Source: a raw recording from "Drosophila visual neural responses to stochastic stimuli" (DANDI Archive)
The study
The authors altered ion channel expression in single cell types of the fly's motion-detection circuit to ask how the timing of excitatory and inhibitory inputs relates to the speed tuning of the direction-selective T4 (light-edge) and T5 (dark-edge) neurons.

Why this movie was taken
It is one of many recordings of T4/T5 responses across genotypes. This female is, going by its label, a genetic control (T4T5_GC6f_CacRNAi): cacophony calcium channel RNAi transgene, no target cell type. Two-photon imaging (930 nm) of the optic lobe in a living fly; GCaMP6f in T4 and T5 brightens as calcium rises. Left: fluorescence, fixed contrast. Right: dF/F against each pixel's 25th percentile in this clip, -31.2% (black) to +382.5% (white), dim pixels damped. The clip is raw frames 1-780 of 12762, 4 averaged per frame (about 0.31 s each), 0 to 59.69 s, assuming 13 Hz (the series header says 3 Hz, taken as an error). Stored frames appear already motion-corrected, so black margins and jumps can occur; bleaching is uncorrected. Horizontal stripes or uniform flicker are probably stray stimulus light. The session used visual stimuli, but what was shown during this clip, and when, is not stored. Scale and orientation are unknown; no structures are labelled.

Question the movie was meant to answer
Where and when, if at all, does T4/T5 calcium signal change during this part of a visual stimulation session in a control fly?

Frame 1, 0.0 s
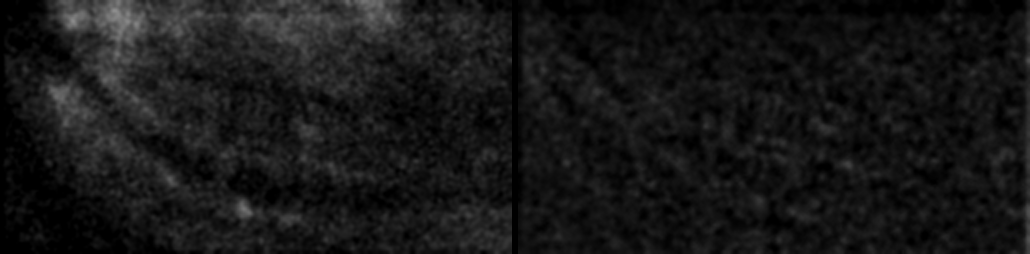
T4 and T5 neurons are the first direction-selective cells in the fly's motion pathway. From other work, T4 dendrites in the medulla compare light-edge signals from neighbouring points in visual space and T5 dendrites in the lobula do the same for dark edges. Each cell combines excitation and inhibition that arrive with different delays, so motion in its preferred direction depolarises it most. Calcium then enters through voltage-gated channels, and the axons report one of four directions to a matching layer of the lobula plate. The study shifts input timing by altering channels such as cacophony in single cell types. This control carries the RNAi transgene without a target, so its inputs should have normal timing.

At the outset the T4/T5 population is near its calcium baseline: dF/F is low and grainy everywhere, and the slightly brighter specks in the close-up are no clearer than noise. Resting GCaMP6f still outlines the neuropil as curved bands separated by a dark gap, with brighter patches and a few bright spots that could be axon terminals or other thick processes, and probably reflect dense expression more than activity. The bands may be lobula plate layers or neighbouring neuropils; without labels I cannot tell. Either no effective motion is being shown, or these cells are not responding to it.

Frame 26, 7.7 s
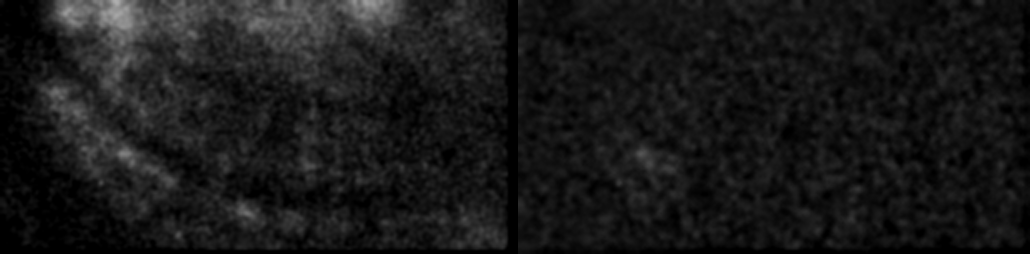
For the first seven seconds or so the T4/T5 population stays near baseline. Then a small group of processes in the outer curved band makes a brief calcium rise: a short stretch brightens in raw fluorescence and dF/F at 7.4 s, well above noise, and is already weaker at 7.7 s. The rest of the band stays quiet. The persistently bright spot farther along the band shows no matching rise, so its brightness at rest probably reflects dense expression.

T4 and T5 are retinotopic, so activity confined to one stretch means a few neighbouring columns, with voltage-gated channels probably admitting calcium into their processes. A local moving edge could drive them, but the faint light level outside the tissue does not change at this moment, so spontaneous activity is at least as likely. The surrounding resting patches keep their places, so tissue movement is an unlikely cause. An event this short is a flicker, not a sustained response, and it has no direction of spread.

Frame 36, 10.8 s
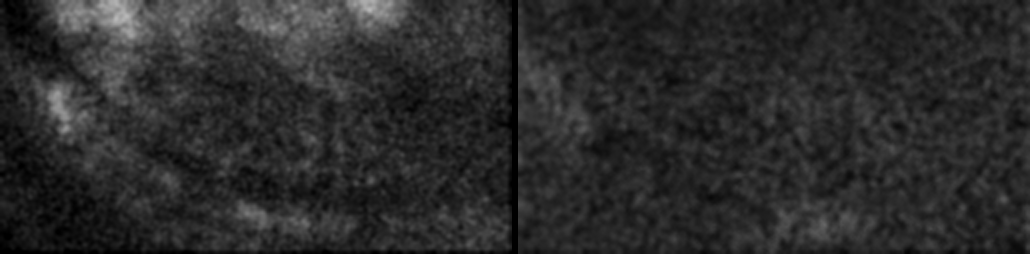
T4/T5 processes now give clear but brief calcium responses, in different places at different times. The weak rise in the outer band fades by 8.3 s and is lost in noise by 8.6 s, so it was only a flicker. A patch deeper in the neuropil starts to rise at about 9.2 s, is strong at 9.8 s, weakens at 10.2 s and is gone by 10.8 s. A row of spots along the outer band, level with it, brightens with it but fades more slowly. By 10.8 s the opposite, densely labelled end of that band is bright in raw fluorescence, with a weaker dF/F rise.

This sequence fits a moving edge driving separate retinotopic columns in turn, each admitting calcium briefly before extrusion and GCaMP6f unbinding end the signal. The simultaneous inner and outer responses could be dendrites and axons of related columns, or different directional layers. A faint rise everywhere, even outside the tissue, starts at about 8.3 s and climbs for roughly two seconds. It is probably stray light from a brightening display, so a light edge, and therefore T4, is the more likely driver.

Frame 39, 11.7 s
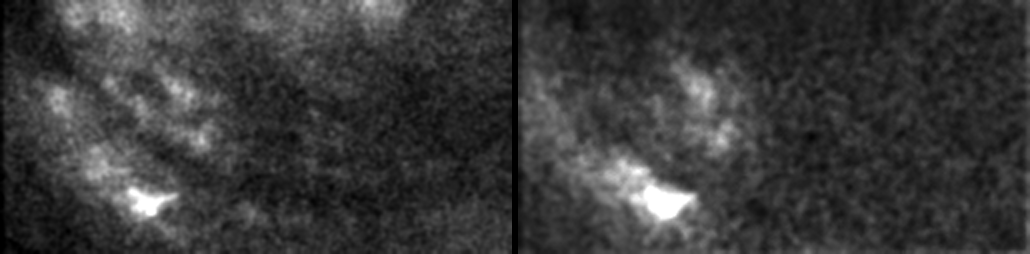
Calcium activity now sweeps along the outer band, passing from one group of T4/T5 processes to the next. The stretch at the densely labelled end, rising weakly at 10.8 s, responds strongly at 11.1 s. The adjacent stretch peaks at 11.4 s and the one beyond it at 11.7 s, both reaching the dF/F display ceiling (about 380%). Each stretch left behind has lost roughly 40% of its signal 0.3 s later and keeps a fainter tail, as expected if calcium is cleared and GCaMP6f unbinds after its driver has moved on. Processes farther along remain quiet.

This ordered hand-off is the strongest evidence so far for an edge crossing neighbouring retinotopic columns, and is hard to explain by spontaneous activity or tissue movement. Because the stray light is still rising, the edge is probably a light one and the responding cells mainly T4. Deeper processes join later, faint at 11.4 s and clear as separate clusters at 11.7 s. They could be another compartment or layer with related receptive fields; the delay alone cannot say which. The response shows robust drive in this control.

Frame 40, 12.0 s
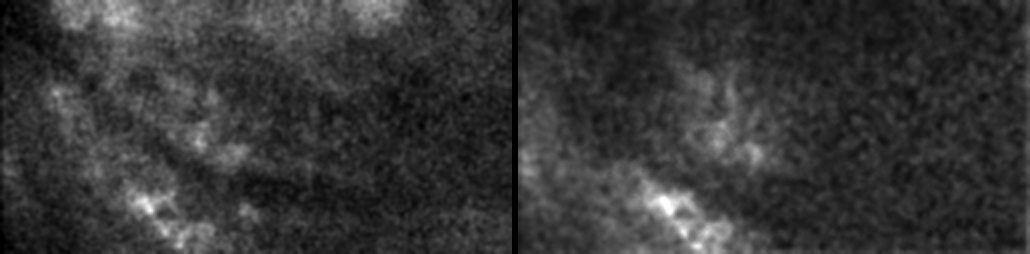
The calcium wave moves on by roughly one more stretch. T4/T5 processes that hit the display ceiling at 11.7 s have already lost much of their signal, while those next along the outer band, quiet a moment ago, now brighten up to the edge of the imaged area. The earlier-driven stretches fade further. Within the formerly saturated stretch, a narrow core stays bright beside a dark gap, so neighbouring processes probably differ in drive or calcium clearance.

The deeper processes now show a hand-off too: their first cluster dims while activity shifts to spots farther along, in the same direction as in the outer band. Bright resting patches elsewhere hold their positions, so tissue movement is an unlikely cause. Two zones advancing together suggest one moving edge or bar crossing two retinotopic arrays, perhaps separate layers or compartments. This strengthens the reading of stimulus-driven activity, though not which cells or direction preferences are involved.

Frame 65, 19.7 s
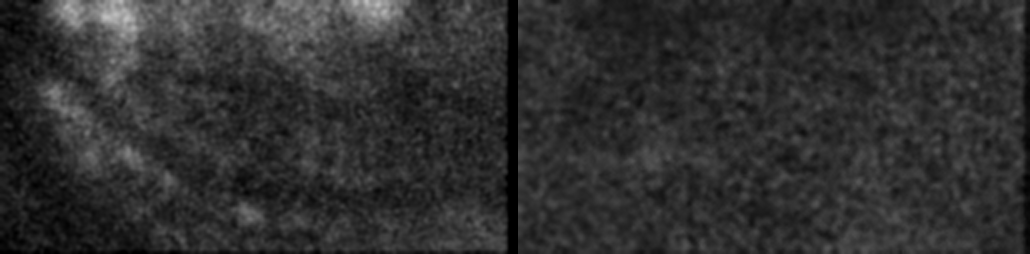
The T4/T5 population finishes its first wave and returns to rest, but a further layer responds on the way. Between about 12.0 and 12.9 s a separate strip beyond the outer band, dark at rest, brightens and hands activity along its length in the wave's direction. Meanwhile the outer band's response runs out along the edge of the imaged area and the deeper response reaches its far cluster at 12.6 s. All are near noise by 13.2 s, apart from a faint spot at the image edge. Decay within about a second fits voltage-gated calcium entry stopping once the edge had passed, with extrusion and GCaMP6f unbinding clearing the rest. The extra strip could be dendrites in another neuropil.

The stray light stays raised, so the display is probably bright and static, which would leave motion detectors without drive. From about 18.2 s, the same short stretch of the outer band that flickered at 7.4 s rises again, modestly but well above noise, peaks near 18.8 s and is weakening at 19.7 s. With a steady light level and no spread, this is probably spontaneous activity of a few processes.

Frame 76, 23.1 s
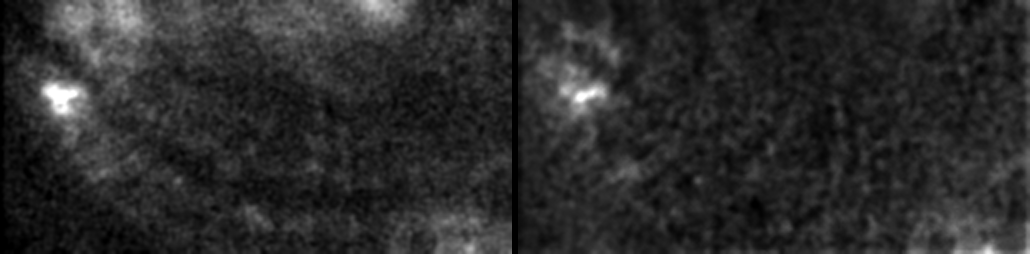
Two distant groups of T4/T5 processes become active in succession, ending about eight seconds of near-rest. At the end of the neuropil away from the band's densely labelled start, a patch of processes begins to rise by 21.5 s and remains raised through 23.1 s, longer than any single stretch stayed bright during the earlier sweep. Then, between 22.8 and 23.1 s, calcium jumps at the densely labelled start: a compact cluster goes from resting brightness to one of the brightest signals in the field, with a weaker, lacy response in adjacent deeper processes.

The long stretch between them stays almost quiet, so this is not yet a wave travelling along the band. The stray light, steady for some ten seconds, begins to fall at about 21.8 s, so a dark edge is probably entering the display; T5, which responds to dark edges, would be the likely driver. The cluster outshines every resting patch, so tissue movement cannot account for it; voltage-gated calcium entry probably does. The weak flicker in the middle of the band faded by about 21 s without developing, so it was not the start of this response.

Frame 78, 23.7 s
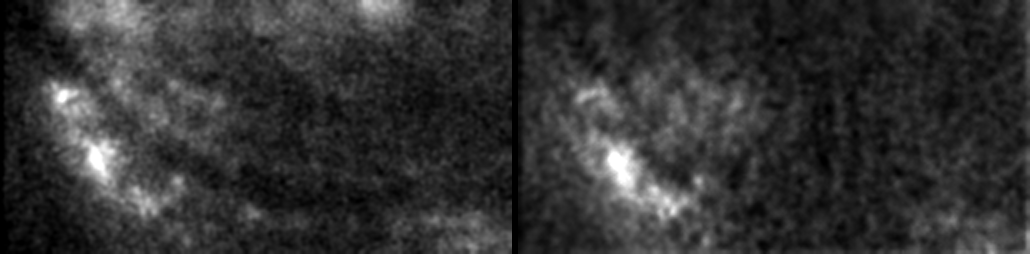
The calcium response at this end of the outer band has become a travelling wave, which the isolated cluster at 23.1 s could not show. That first cluster grows brighter at 23.4 s, as T4/T5 processes farther along the band jump from near rest to the display ceiling and a third group begins to rise. By 23.7 s the first cluster has lost nearly half of its signal, the second stays strong and extends onward, and the third has strengthened. Several groups overlap in time, so either the driver crosses neighbouring columns quickly or GCaMP6f outlasts each cell's drive.

Deeper processes brighten too, more weakly and diffusely, and their activity also spreads away from the starting end. Two zones advancing together again fit one edge or bar crossing retinotopic arrays, with calcium entering briefly at each column. The raised patch at the opposite end fades as this wave builds, so it probably belongs to a separate, earlier drive.

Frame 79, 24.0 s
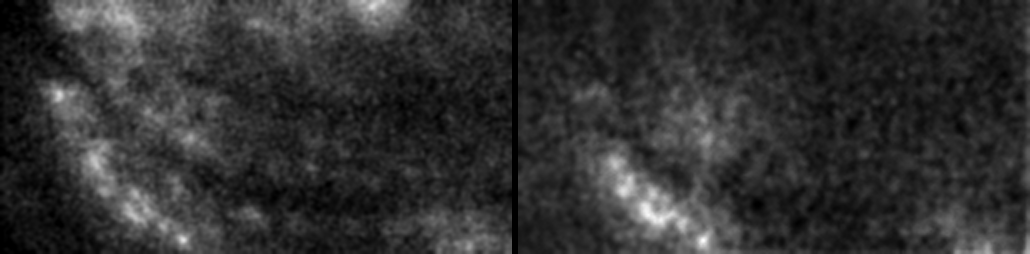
The calcium wave advances about one more stretch along the outer band, with T4/T5 processes handing off activity as they did in the earlier sweep. The second group, at the display ceiling at 23.7 s, drops to moderate spots by 24.0 s. The third group becomes the strongest, and a new bright spot appears just beyond it, where the band meets the edge of the imaged area. The first cluster is down to about a quarter of its peak.

The front is now a chain of separate spots, none as bright as the second group was. These may be clusters of terminals or dendrites from neighbouring columns, whose drive or GCaMP6f content differs.

The deeper activity also shifts the same way, though it stays weak and diffuse. This fits one edge or bar still crossing retinotopic columns, with calcium entry ending soon after it passes. The patch at the opposite end remains faintly raised, so its earlier fading was incomplete.

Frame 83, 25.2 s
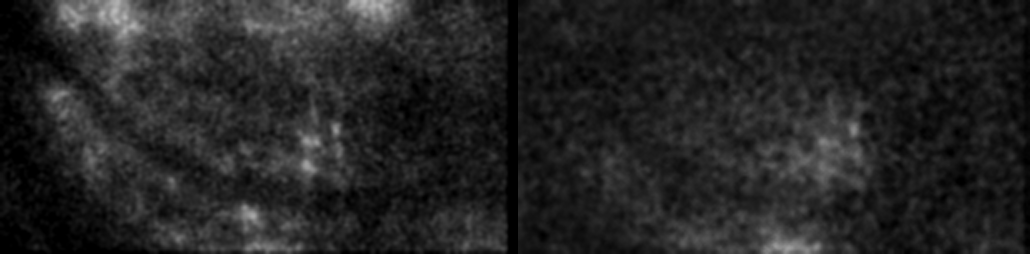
The calcium wave runs on through both zones and is now dying away. In the outer band, T4/T5 processes just beyond the 24.0 s front surge past the dF/F ceiling at 24.3 s, the strongest response of this sweep. By 24.6 s they have broken up into weaker spots, and the next stretch, skirting the edge of the imaged area, takes over and holds through 24.9 s. By 25.2 s it has lost much of its signal but is still at least as strong as the deeper spots.

The deeper processes sharpen from diffuse activity into a distinct branched cluster at 24.6 s. Their activity then shifts onward and ends as a few spots at the far end at 25.2 s, while the part lit first is near rest. The stray light has fallen through the whole episode, so this parallel advance fits a dark edge crossing retinotopic columns and driving mainly T5. The path and direction in both zones repeat those of the first wave, as expected if T4 and T5 cells with the same preferred direction share a layer of the lobula plate. Uneven peak size probably reflects differences in drive or in how much of each process lies in the focal plane.

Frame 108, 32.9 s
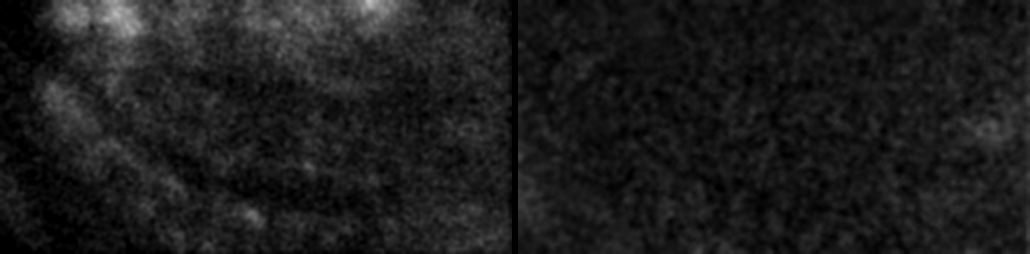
The T4/T5 population returns to rest after the second calcium wave and stays there for most of this interval. The deeper cluster and the outer band, both still active at 25.2 s, have almost lost their signal by 26.5 s, with only a trace in the deeper processes, and are lost in noise by 27.7 s. The persistently bright spot rises slightly above rest around 25.5 s, so the wave touched it only weakly. As after the first sweep, this fits calcium entry stopping once the driver passes, then extrusion and GCaMP6f unbinding.

Roughly five quiet seconds coincide with stray light back at its starting level, so the display is probably dark and static, giving motion detectors nothing to respond to. At about 32.6 s that light starts to climb, and at 32.9 s deeper processes at the end opposite the second wave's start show a local rise. It exceeds both the noise and the general light increase, so a new light edge is probably beginning to drive them.

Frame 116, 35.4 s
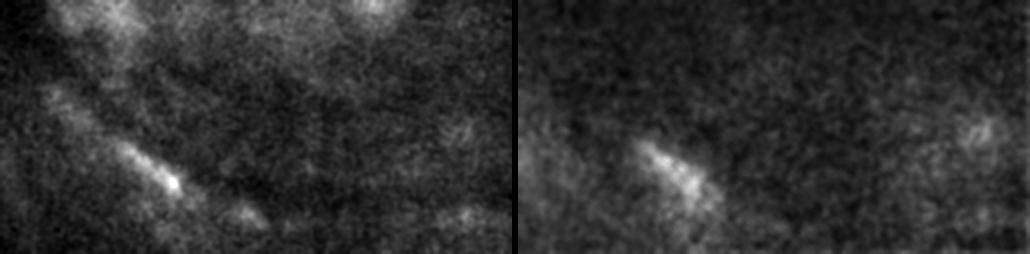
A third calcium wave crosses the T4/T5 processes, now in the opposite direction to the second and along a different strip of the outer band. The first strong activity at 33.8 s is scattered: separate patches in the outer band and two in the deeper processes. By 34.5 s a cluster at the persistently bright spot exceeds the dF/F ceiling. The front passes to neighbouring processes at 35.1 s and on at 35.4 s, toward the band's densely labelled start, while processes just left behind fade. The first two waves ran along the band's outer side; this one runs along its inner side, with little overlap. That fits neighbouring lobula plate layers, which in other work carry opposite directions of motion [PMC7069908].

The stray light is rising, so the driver is probably a light edge moving the other way, and the cells mainly T4. The dark strip beyond the band, which also lit up late in the first wave but not in the second, responds again from 34.5 to 35.1 s, now with its order reversed. A strip active for both directions when light rises, and silent when it fell, could be T4 dendrites in the medulla.

The deeper patches draw together into a branched strip, then vanish by 35.1 s, so the two zones do not advance in parallel here. The patch from 32.9 s is visible again at 35.4 s, apart from the wave, so it may be driven separately.

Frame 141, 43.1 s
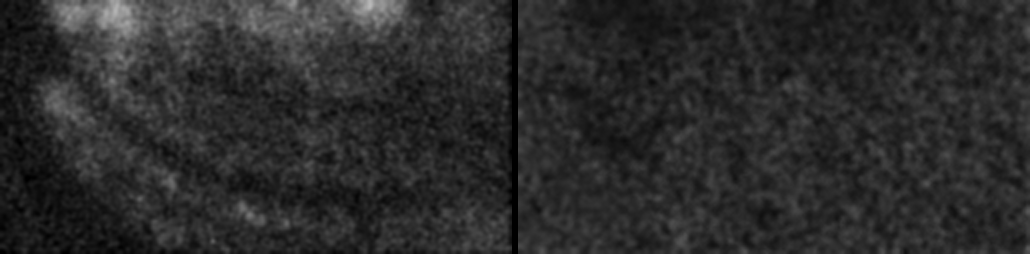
The third calcium wave ends, and a separate T4/T5 response follows it at the other end of the neuropil. The outer-band processes reach the densely labelled start by 36.0 s and are nearly lost in noise by 36.6 s. The patch at the opposite end, already raised at 35.4 s, keeps growing after the band has cleared: both its deeper part and its outer-band part peak at 37.2 s. It then fades, is concentrated in the outer-band part at 37.8 s, and is near rest by 38.5 s.

Because this signal rises while the wave dies, slow calcium extrusion or GCaMP6f unbinding cannot explain it. Its processes were probably receiving new drive, from another part of the stimulus or from columns whose receptive fields the edge reached later. Afterwards the stray light stays high and steady, so the display is probably bright and static. Only faint, local rises appear, along the band at 39.4 and 40.6 s and at its densely labelled start up to about 42.5 s. They do not spread and may be spontaneous. By 43.1 s no response remains, while the resting patches hold their places, which suggests that no effective motion is reaching these columns.

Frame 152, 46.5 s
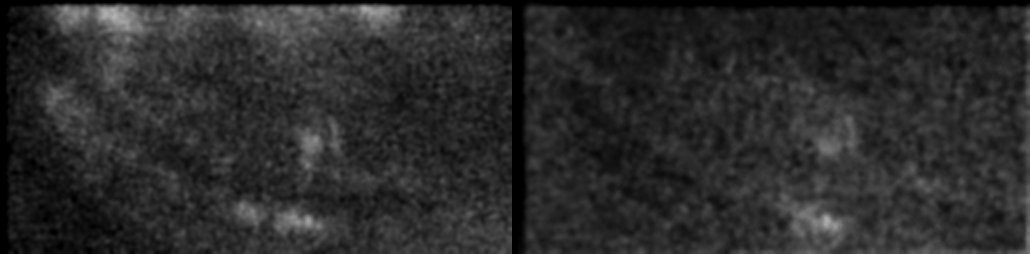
Calcium activity returns to T4/T5 after about seven quiet seconds, and probably moves inward from one side. Apart from a one-frame flicker of a few outer-band processes at 44.0 s, the first to respond lie at the end of the neuropil away from the densely labelled start of the outer band. They are faint at the edge of the imaged area by 44.9 s, then form a broader patch reaching inward at 45.8 s. By 46.5 s that patch has mostly faded, while two compact groups farther inward have brightened: one in the outer band, beside its persistently bright resting spot, and one deeper with a curved process.

The frame also shifts at 46.5 s, but the resting spot remains beside the new outer signal and the deeper group had no resting counterpart, so movement alone cannot explain them. Calcium entry as a new edge or bar reaches these columns is more likely; the stray light is still high, so it does not yet show the edge's contrast. Two steps do not yet establish a wave. The simultaneous groups could be separate compartments or layers with related receptive fields.

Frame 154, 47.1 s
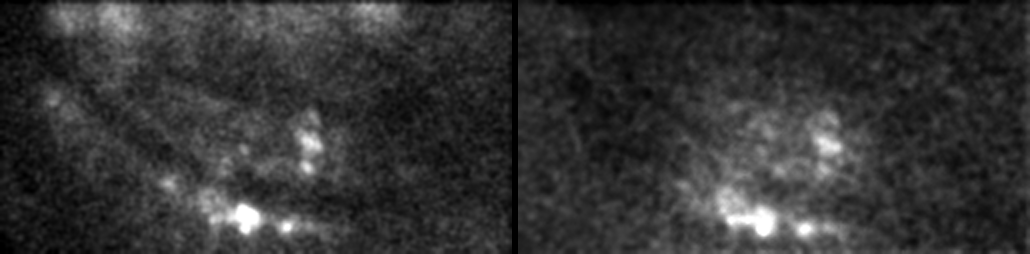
A fourth calcium wave is now under way in T4/T5, and it confirms the inward progression that was tentative at 46.5 s. The deeper group surges first: by 46.8 s it is a branched cluster at the dF/F ceiling, and by 47.1 s it has dropped to separate spots while weak, diffuse activity appears beside it. In the outer band, the group active at 46.5 s strengthens at 46.8 s, then shrinks to a compact spot as neighbouring processes toward the densely labelled start reach the ceiling. A fainter front lies beyond them.

The outer response occupies the inner side of the band, the strip the third wave used, and both zones shift in the third wave's direction. This fits an edge or bar crossing retinotopic columns and driving a layer that prefers this direction. The deeper peak comes about 0.3 s earlier, but different columns are being compared, so this need not be a conduction or synaptic delay.

The persistently bright spot rises strongly, as it did in the third wave but not in the first two, so its processes are probably both densely labelled and selective for this direction.

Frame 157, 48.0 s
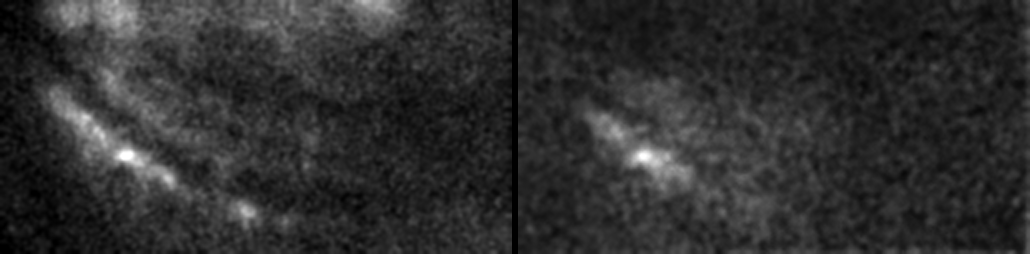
The fourth calcium wave runs on along the outer band and reaches its densely labelled start, as successive T4/T5 groups take up the response. The saturated cluster of 47.1 s gives way at 47.4 s to a long, moderately active stretch. Its leading part becomes the strongest by 47.7 s while a tail trails behind, and at 48.0 s activity peaks in a compact spot farther on, with a front reaching the band's end. The broad, dimmer middle phase probably reflects many columns overlapping in time, or weaker drive or labelling there.

The deeper processes advance the same way, but more weakly: their bright cluster fades as neighbours rise at 47.4 s, then activity becomes diffuse and by 48.0 s is a faint patch beside the outer front. This parallel progression supports one edge or bar crossing both arrays.

The persistently bright spot has fallen to about a third of its peak by 48.0 s, as its driver moves on. The stray light has just begun to dip, a first hint that this edge is dark.

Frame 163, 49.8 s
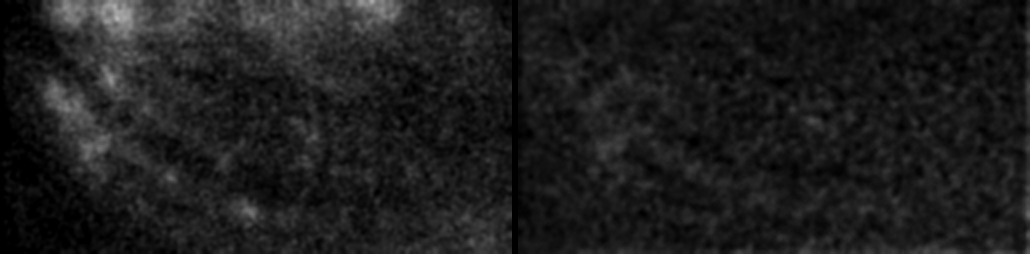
The fourth calcium wave reaches the end of both T4/T5 zones and dies there. At 48.3 s, the compact outer-band spot that led at 48.0 s has faded, and the processes at the band's densely labelled start light up together as a broad patch. Just across the dark gap, a deeper cluster jumps to the dF/F ceiling. This cluster sits on a spot visible at rest, so its processes are probably both well labelled and strongly driven.

The deeper cluster loses about half its signal by 48.6 s, the outermost processes of the band hold on until then, and both are weak by 49.2 s, consistent with calcium entry ending as an edge leaves these columns. Faint spots farther out at 48.6 s could be the wave's last step, but a slight image shift makes that uncertain. By 49.8 s the population is essentially at rest, with at most a trace at the band's start.

The stray light now falls steeply, so the edge was probably a dark one and the cells mainly T5. The strip beyond the outer band, which answered both episodes of rising light, stayed silent, as it did in the other episode of falling light; that supports reading it as T4 dendrites.

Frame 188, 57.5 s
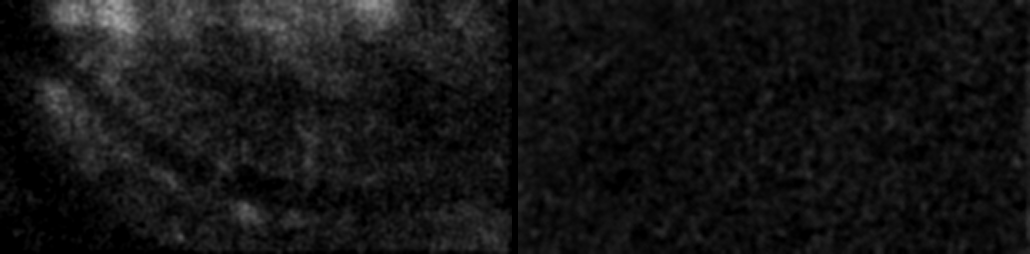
The T4/T5 population finishes recovering from the fourth wave and stays at rest. The last trace of calcium at the densely labelled start of the outer band and the deeper cluster beside it, still slightly raised at 49.8 s, is nearly gone by 51.1 s. After that only one thin process at the opposite end flickers weakly at about 52.5 s, and no group clearly responds through 57.5 s. The resting patches and the persistently bright spot stay visible in place, so the tissue has not moved out of focus.

The stray light is back at its lowest level from about 51 s, so the rest probably reflects a dark, static display. The light has now risen twice, from about 8 and 32.6 s, and fallen in between and again in the fourth wave, and each change brought one calcium episode. This repeating sequence makes spontaneous activity an unlikely source of the waves. With about 24 s between the two rises, the next light edge would be due near 57 s; none has appeared yet.

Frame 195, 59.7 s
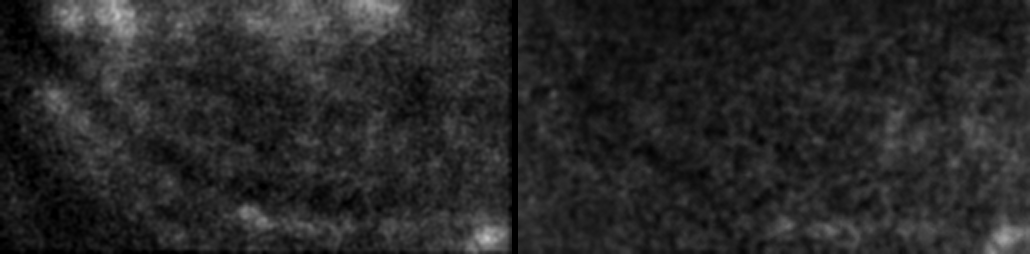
A fifth calcium response begins in T4/T5 as the stray light rises for the third time, from about 57.8 s and some 25 s after the previous rise, so the cycle repeats closely. Between 58.5 and 59.1 s a compact cluster at the outer band's far end, away from its densely labelled start, brightens in raw fluorescence and dF/F while a diffuse patch of deeper processes rises. By 59.7 s the cluster is still bright, the deeper patch is weaker and more broken up, and a faint row of processes is raised between the cluster and the persistently bright spot.

A new light edge probably drives voltage-gated calcium entry here, which would make T4 the main responder. Early patches on this side of the neuropil preceded waves in both directions, so the direction is open. The rise everywhere, even outside tissue, is stray light; the cluster far exceeds it. The clip ends before any hand-off is clear.

